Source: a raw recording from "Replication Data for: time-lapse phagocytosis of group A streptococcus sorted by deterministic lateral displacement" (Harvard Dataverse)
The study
The authors sort heat-killed group A Streptococcus by size in a microfluidic device, into a small fraction (singlets, doublets, clusters up to about 10 µm) and a large-cluster fraction, and film human neutrophils with each.

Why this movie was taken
It is one of two fields of the large-cluster fraction (over about 10 µm); two fields of the small fraction allow comparison. There is no bacteria-free control. Bacteria settled on a coated coverslip, live neutrophils were added, and imaging began about 30 min later at 37 °C, 5% CO2; no later stimulus is recorded. Grey: DIC. Green: bacteria stained with Oregon Green 488, a dye that can bleach and does not report viability. Blue: Hoechst 33342 nuclear stain; bright bacteria may show faintly in it. Channel identities are inferred from the images. Widefield, one plane, so overlap does not distinguish attached from internalised bacteria. 95 frames, one every 2 min, 0 to 188 min; 0.243 µm per pixel, field about 243 µm wide, cropped by the authors. Contrast is fixed, with no bleach or drift correction; the brightest pixels may clip. Brightness is not comparable with the small-fraction movies.

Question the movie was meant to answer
How, if at all, do neutrophils interact with large bacterial clusters over time, and do the clusters or the cells change?

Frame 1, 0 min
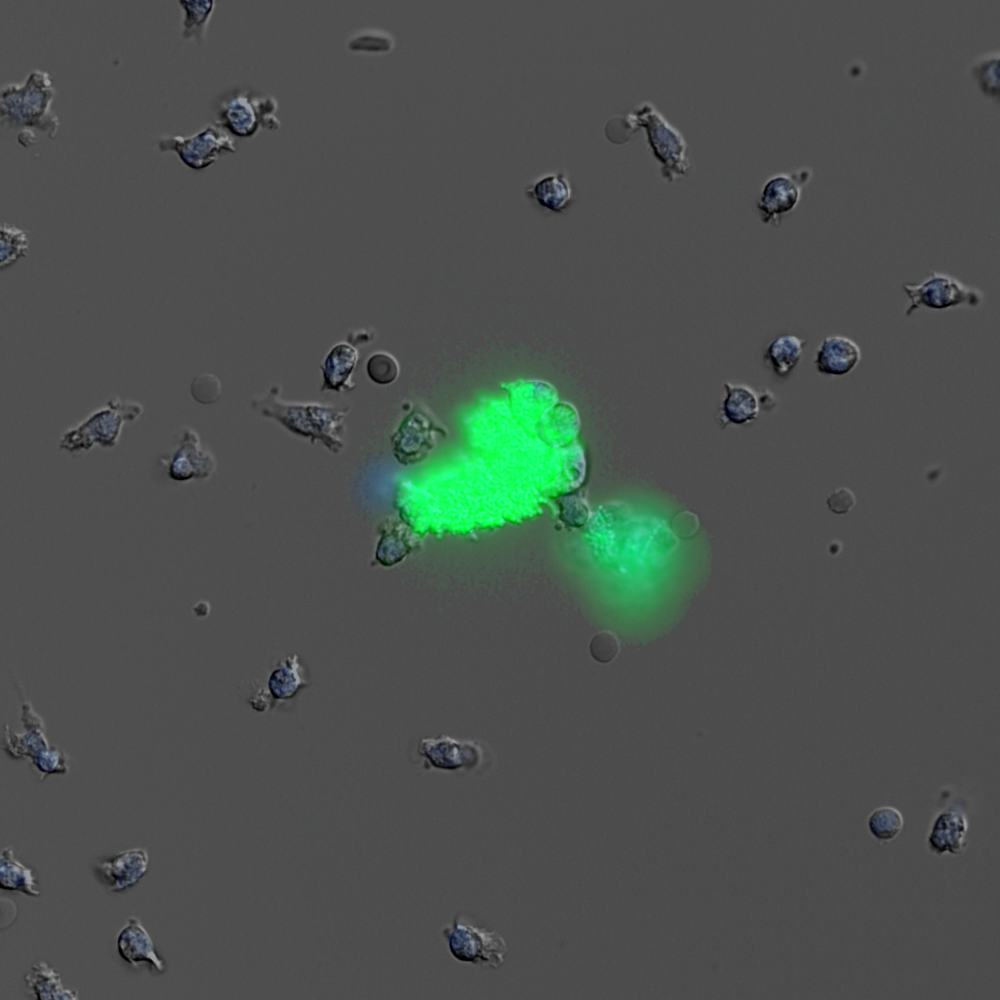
The system pairs human neutrophils with heat-killed group A Streptococcus in a clump far larger than any one cell can swallow. A neutrophil normally crawls toward bacterial products and complement fragments, binds its target through surface receptors, and wraps actin-driven membrane around it to form a phagosome. The main cluster here is roughly 45-50 µm long, against cells about 10 µm across, so the experiment asks what neutrophils do instead: ignore it, gather on it, strip off pieces, or die against it. Because the bacteria are dead, growth and live toxin secretion cannot drive the outcome.

About 30 min after addition, contact is already under way. Several rounded neutrophils line one flank of the main cluster, another touches its opposite end, and one sits between it and a second, mostly out-of-focus bacterial mass. Oregon Green overlaps some of these cells, but one widefield plane cannot say whether they contain bacteria or lie over or under them. Most neutrophils remain scattered, many with ruffles, leading protrusions or tails that suggest active crawling. Smooth discs without nuclear stain are probably red cells. The diffuse Hoechst patch beside the cluster is probably an out-of-focus nucleus, though released DNA is possible.

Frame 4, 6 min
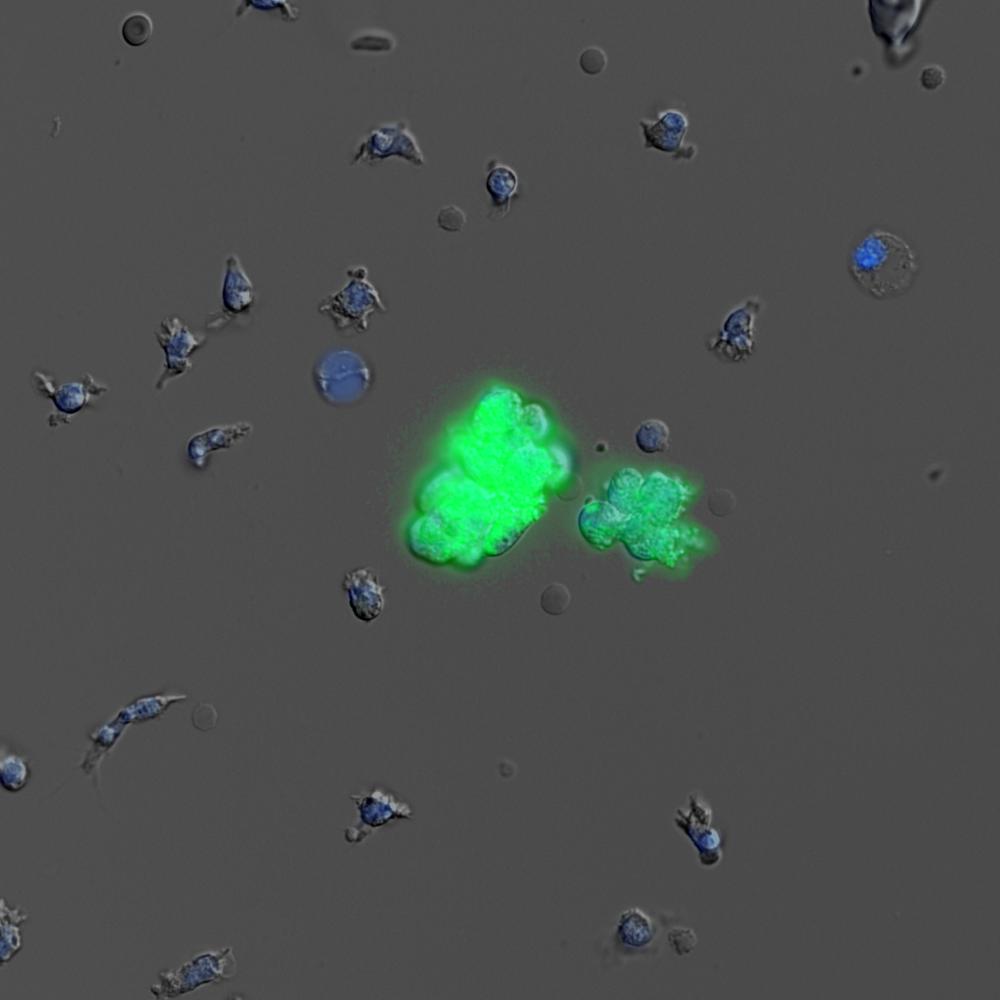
Neutrophils are rapidly gathering on the bacteria and staying there, turning a partly exposed clump into a mixed mass of cells and streptococci. Rounded cells first covered the end of the main cluster opposite the initially occupied flank, then spread over much of its surface; by 6 min, bacterial texture remains clearest along one lower edge, where a flattened cell now lies. Their spreading probably reflects receptor-driven adhesion and an attempt to engulf a target too large for one cell, though ingestion is unproven.

The neutrophil between the masses stays with the smaller one, where several rounded cells become visible. This mass also comes into focus, so settling or being pulled down could explain part of its apparent compaction.

The Hoechst patch resolves into a smooth, swollen body with diffuse staining throughout, now favouring a dying cell with dispersed chromatin over an ordinary blurred nucleus. A pale, round cell with a bright, eccentric nucleus has also appeared, possibly dying. Neither touches the cluster in these frames, so bacterial contact cannot be assumed as the cause.

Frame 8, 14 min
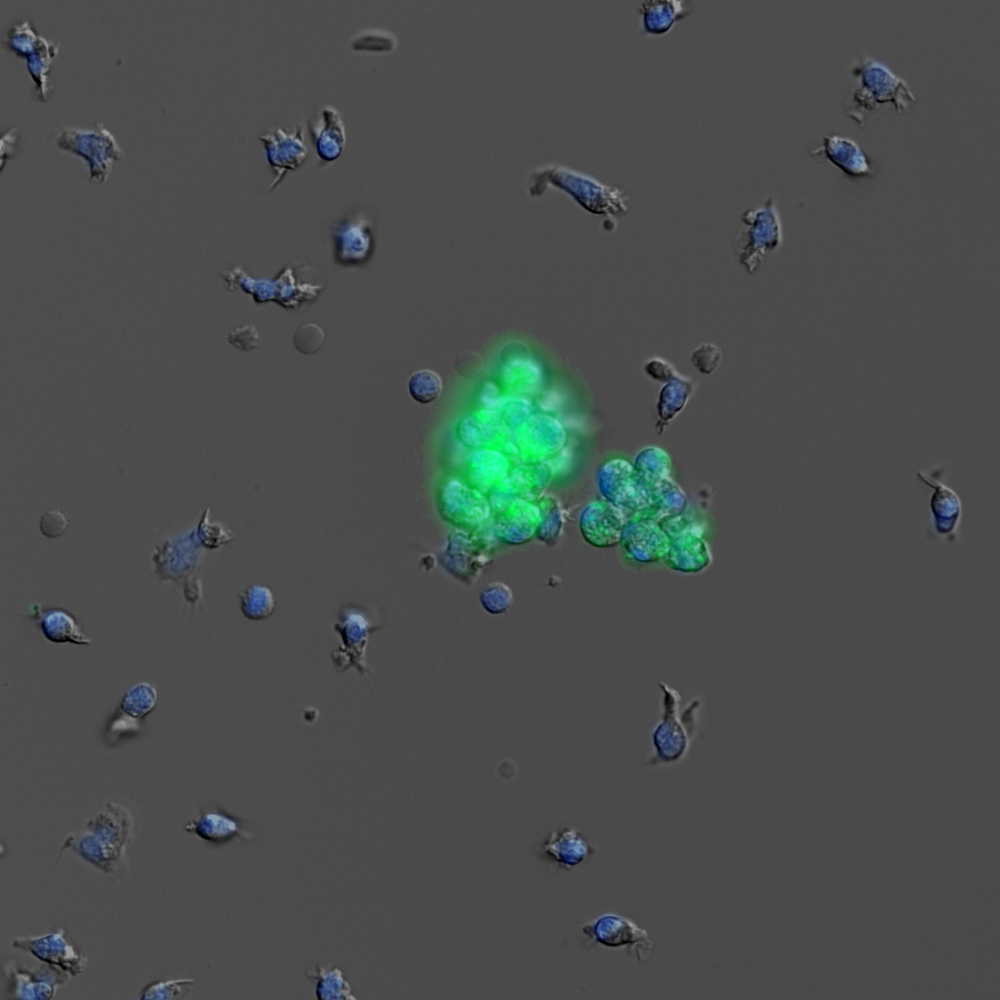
Neutrophils are now dividing the bacterial surface among themselves, most clearly on the smaller mass. Four or five rounded cells become about seven or eight, several filled with speckled Oregon Green. The ragged streptococcal fringe facing away from the main cluster persists until 12 min, when a ruffled, crawling neutrophil lies beside it; by 14 min a round, brightly labelled cell occupies that spot. Probably the newcomer spread over the fringe and began engulfing it, although I cannot prove identity or uptake across one two-minute gap.

On the main cluster, the exposed lower edge disappears beneath cells by 10 min. Polarised neutrophils reach toward that end at 12 min and touch it at 14 min, consistent with chemotaxis. The dimmer Oregon Green, with sharper cell outlines, may reflect bacterial redistribution, focus change or bleaching; it does not show digestion.

Both suspected dying cells had left their positions by 8 min, so they were probably loosely attached or floating.

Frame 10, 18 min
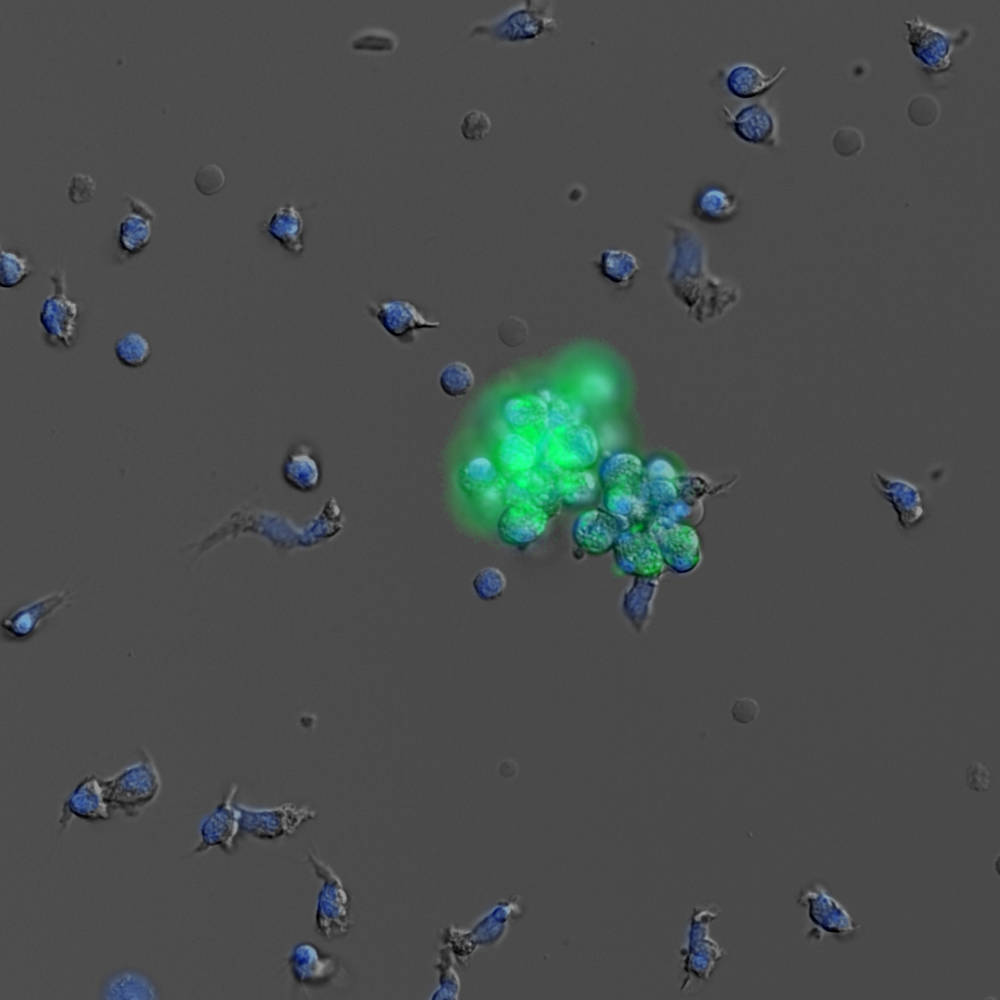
The neutrophil-covered masses are joining. At 14 min a gap separates them; at 16 min a stretched neutrophil spans it, and by 18 min cells of both masses touch. The main cluster mostly pivots: its lower end and the smaller mass barely move, while the far end swings roughly 15 µm toward the smaller mass and leaves focus, mostly between 16 and 18 min. Stationary objects on the coverslip rule out stage drift. Bridging and attached neutrophils probably pull on the bacteria with actomyosin, rolling a weakly anchored cluster, although flow or passive tipping remains possible.

Recruitment continues. One neutrophil probably crawls to the smaller mass from below at about 8-9 µm/min, its steady approach strengthening the case for chemotaxis; another ruffled cell reaches its outer side. In other systems such gathering is amplified by LTB4, untested here. Two smooth, round nucleated cells stay close without joining, so proximity alone does not trigger engagement. Neither cluster is visibly being broken up.

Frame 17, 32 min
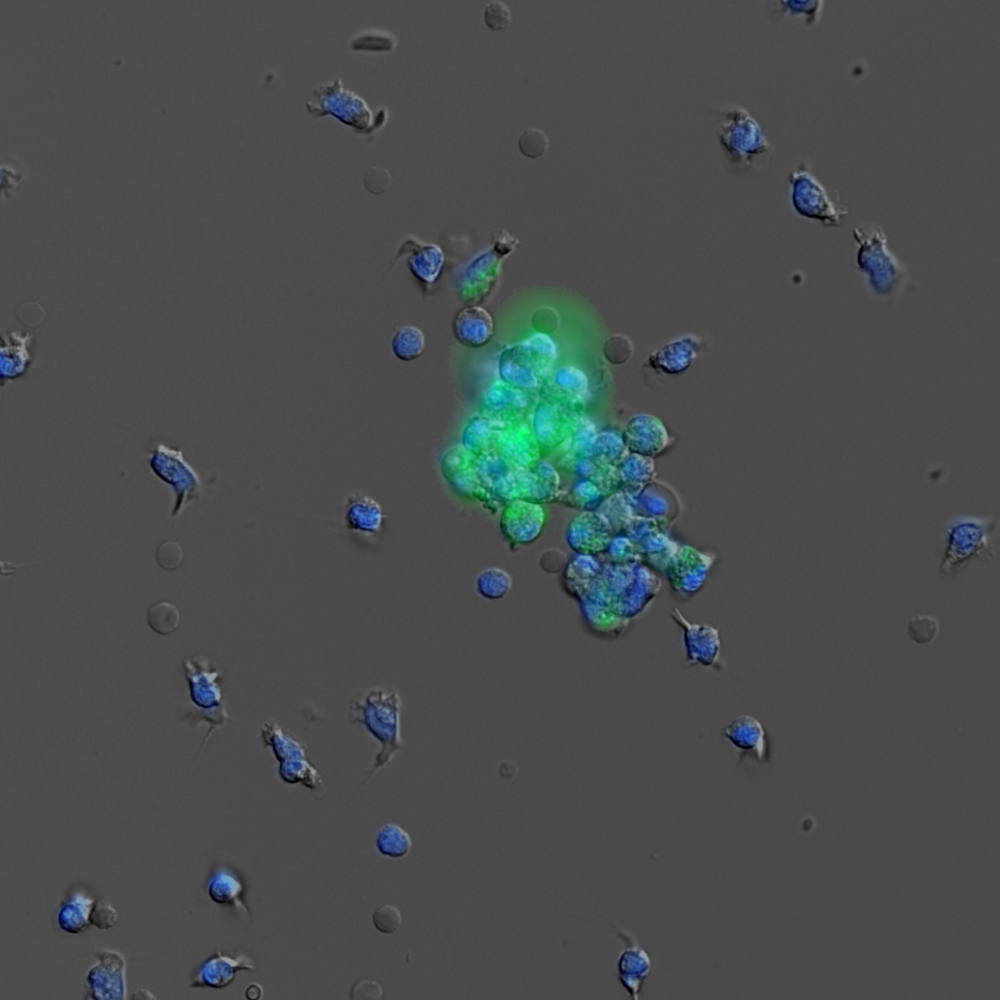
Neutrophils are now loosening and redistributing the bacteria as well as covering them. By 30 min, a ruffled neutrophil at the free upper edge of the main cluster carries Oregon Green. By 32 min, probably the same cell has crawled about 10 µm clear, its ruffled front facing outward and labelled material in its rear. This is the best evidence yet that a cell can strip off a small load and leave, although the load could be surface-bound.

The smaller mass lengthens from roughly 30 to nearly 50 µm as its tight rosette opens and cells accumulate at its lower end. Speckles of label lie in separate rounded cells, consistent with sharing the bacteria into cell-sized portions; recruits and cells shifting outward could both contribute.

The main cluster's blurred end swings back more than 20 µm, mostly between 24 and 28 min. That reversal weakens my account of a steady pull toward the smaller mass, favouring a loosely anchored end moved by changing cell traction or flow. Its core remains intact.

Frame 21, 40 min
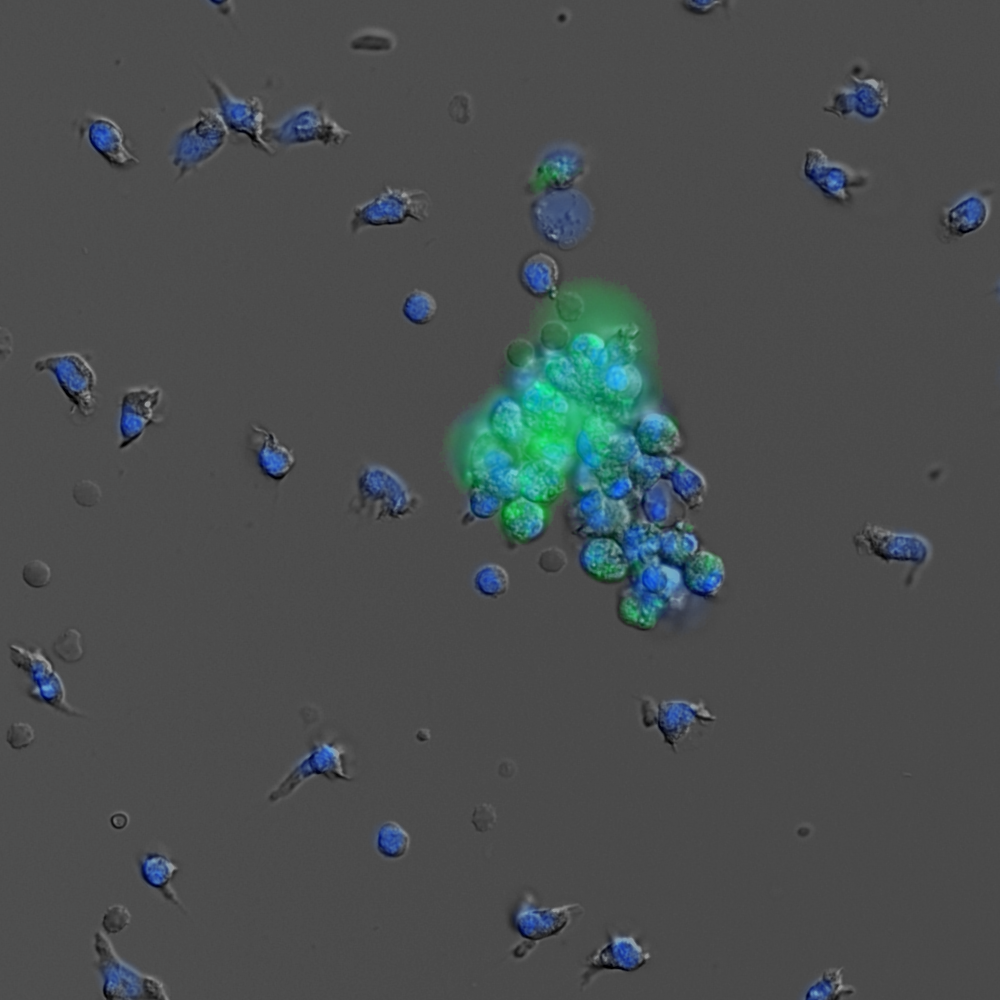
Neutrophils keep joining and covering the bacteria, while one carries a small share away. Probably the same labelled cell seen leaving at 32 min crawls about 30 µm further, fastest at first, then rounds up and barely advances after 38 min. Its Oregon Green stays with it, mostly toward the rear, as its shape changes, so the load is firmly held, though internalisation remains unproven. No second cell leaves with such a load, and the core persists.

A ruffled cell reaches the main cluster's flank at 36 min and looks rounded by 38 min, consistent with the shift from crawling to adhesion and attempted engulfment. At the smaller mass's lower tip, an unlabelled neutrophil touches at 34-36 min; by 38 min a similar cell lies clear, so contact may be reversible.

A swollen cell with diffuse Hoechst, probably dying, enters from outside and travels roughly 50-80 µm per frame, far faster than crawling. Such drift points to fluid flow, which could also help swing the cluster's loose end, now shifted about 12 µm again.

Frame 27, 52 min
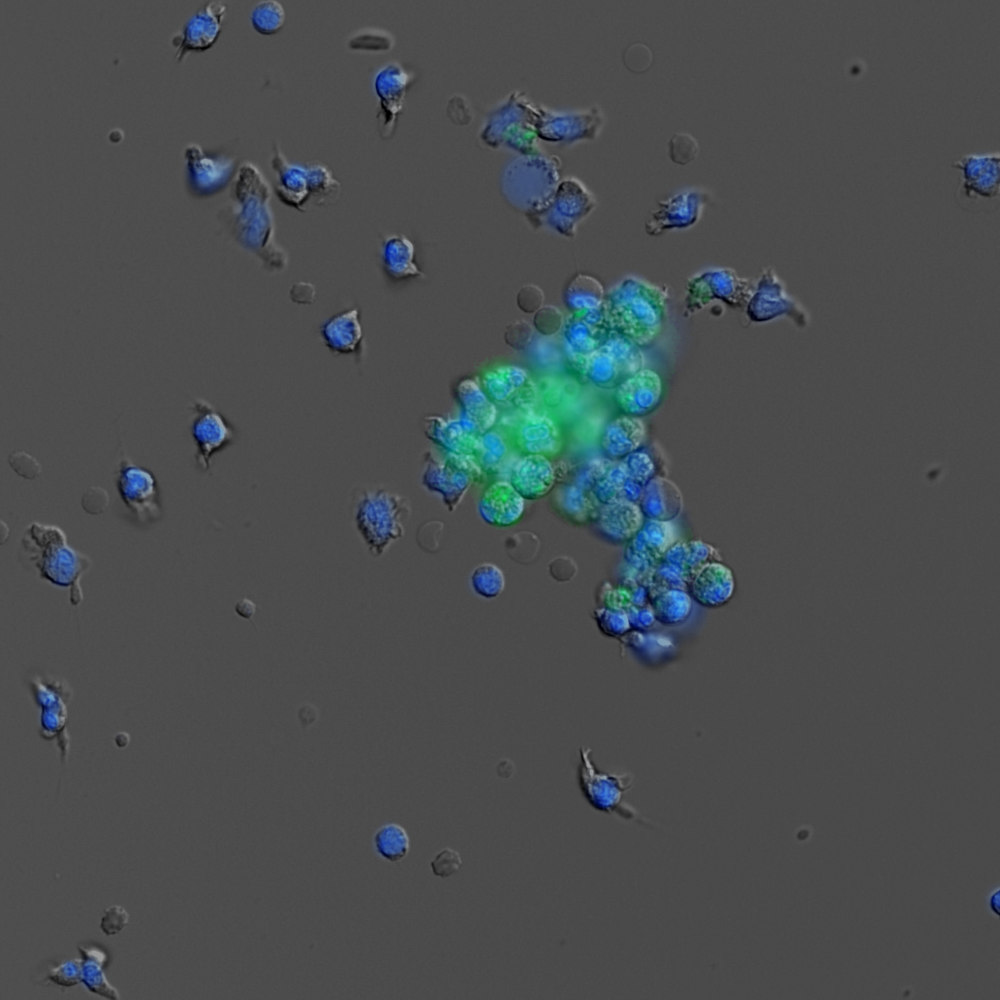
Neutrophils continue sharing out the bacteria, and a second cell may now be carrying a portion away. At 46 min a cell sits on the main cluster's outer flank; by 48 min that edge has lost its sharp cell, and a ruffled neutrophil with Oregon Green lies about 15 µm away, still clear at 52 min. That is a plausible crawling distance, but I cannot see it detach, so it could be a passing cell that already carried label.

The main cluster's blurred upper end resolves by 44 min into an arm of neutrophils, several round and speckled with label. Bacteria-laden cells probably shift outward or settle, while ruffled newcomers join the opposite flank. A blurred, labelled core remains. The arm also meets a pale, rounded cell that had barely moved, so that contact need not be chemotaxis.

The swollen cell with diffuse Hoechst stops drifting beside the first labelled carrier. By 52 min three neutrophils border it, probably holding or probing a dying cell; engulfment is not shown.

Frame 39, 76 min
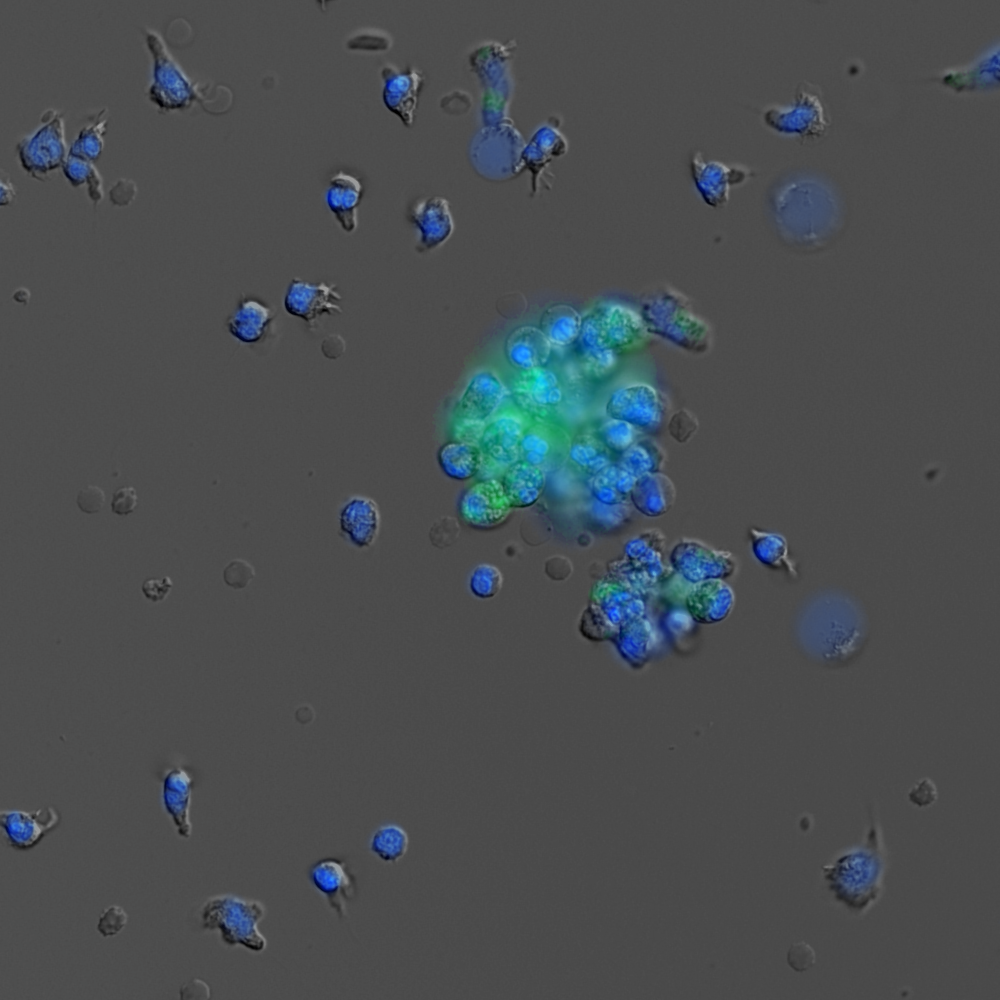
The aggregate is separating again as neutrophils carry on redistributing the bacteria. The bridge thins into blurred cells, parts around 68 min, touches again at 72 min and lies open by 76 min. Its cells probably draw back into the main cluster, which changes from an angular sheet with an arm to a rounded mound with a wide out-of-focus glow. Competing traction would explain this; the labelled core remains.

The second label-carrying neutrophil hovers near the cluster until 58 min, then crawls roughly 80 µm in 18 min to the edge of the field, its Oregon Green held mostly in the rear. That makes its load a firmly held one, though its origin remains unseen. Another labelled, ruffled cell at the main cluster's upper edge stretches outward on a thin strand at 66 and 74 min without leaving, so rear adhesion probably holds it.

Several cells on the cluster are now pale and smooth with compact, off-centre nuclei, possibly dying. Two swollen cells with diffuse Hoechst cross the edge of the field at 74 min and lie away from the bacteria by 76 min, so they drifted in rather than forming here. The earlier one remains intact beside the first carrier, so it has not been engulfed.

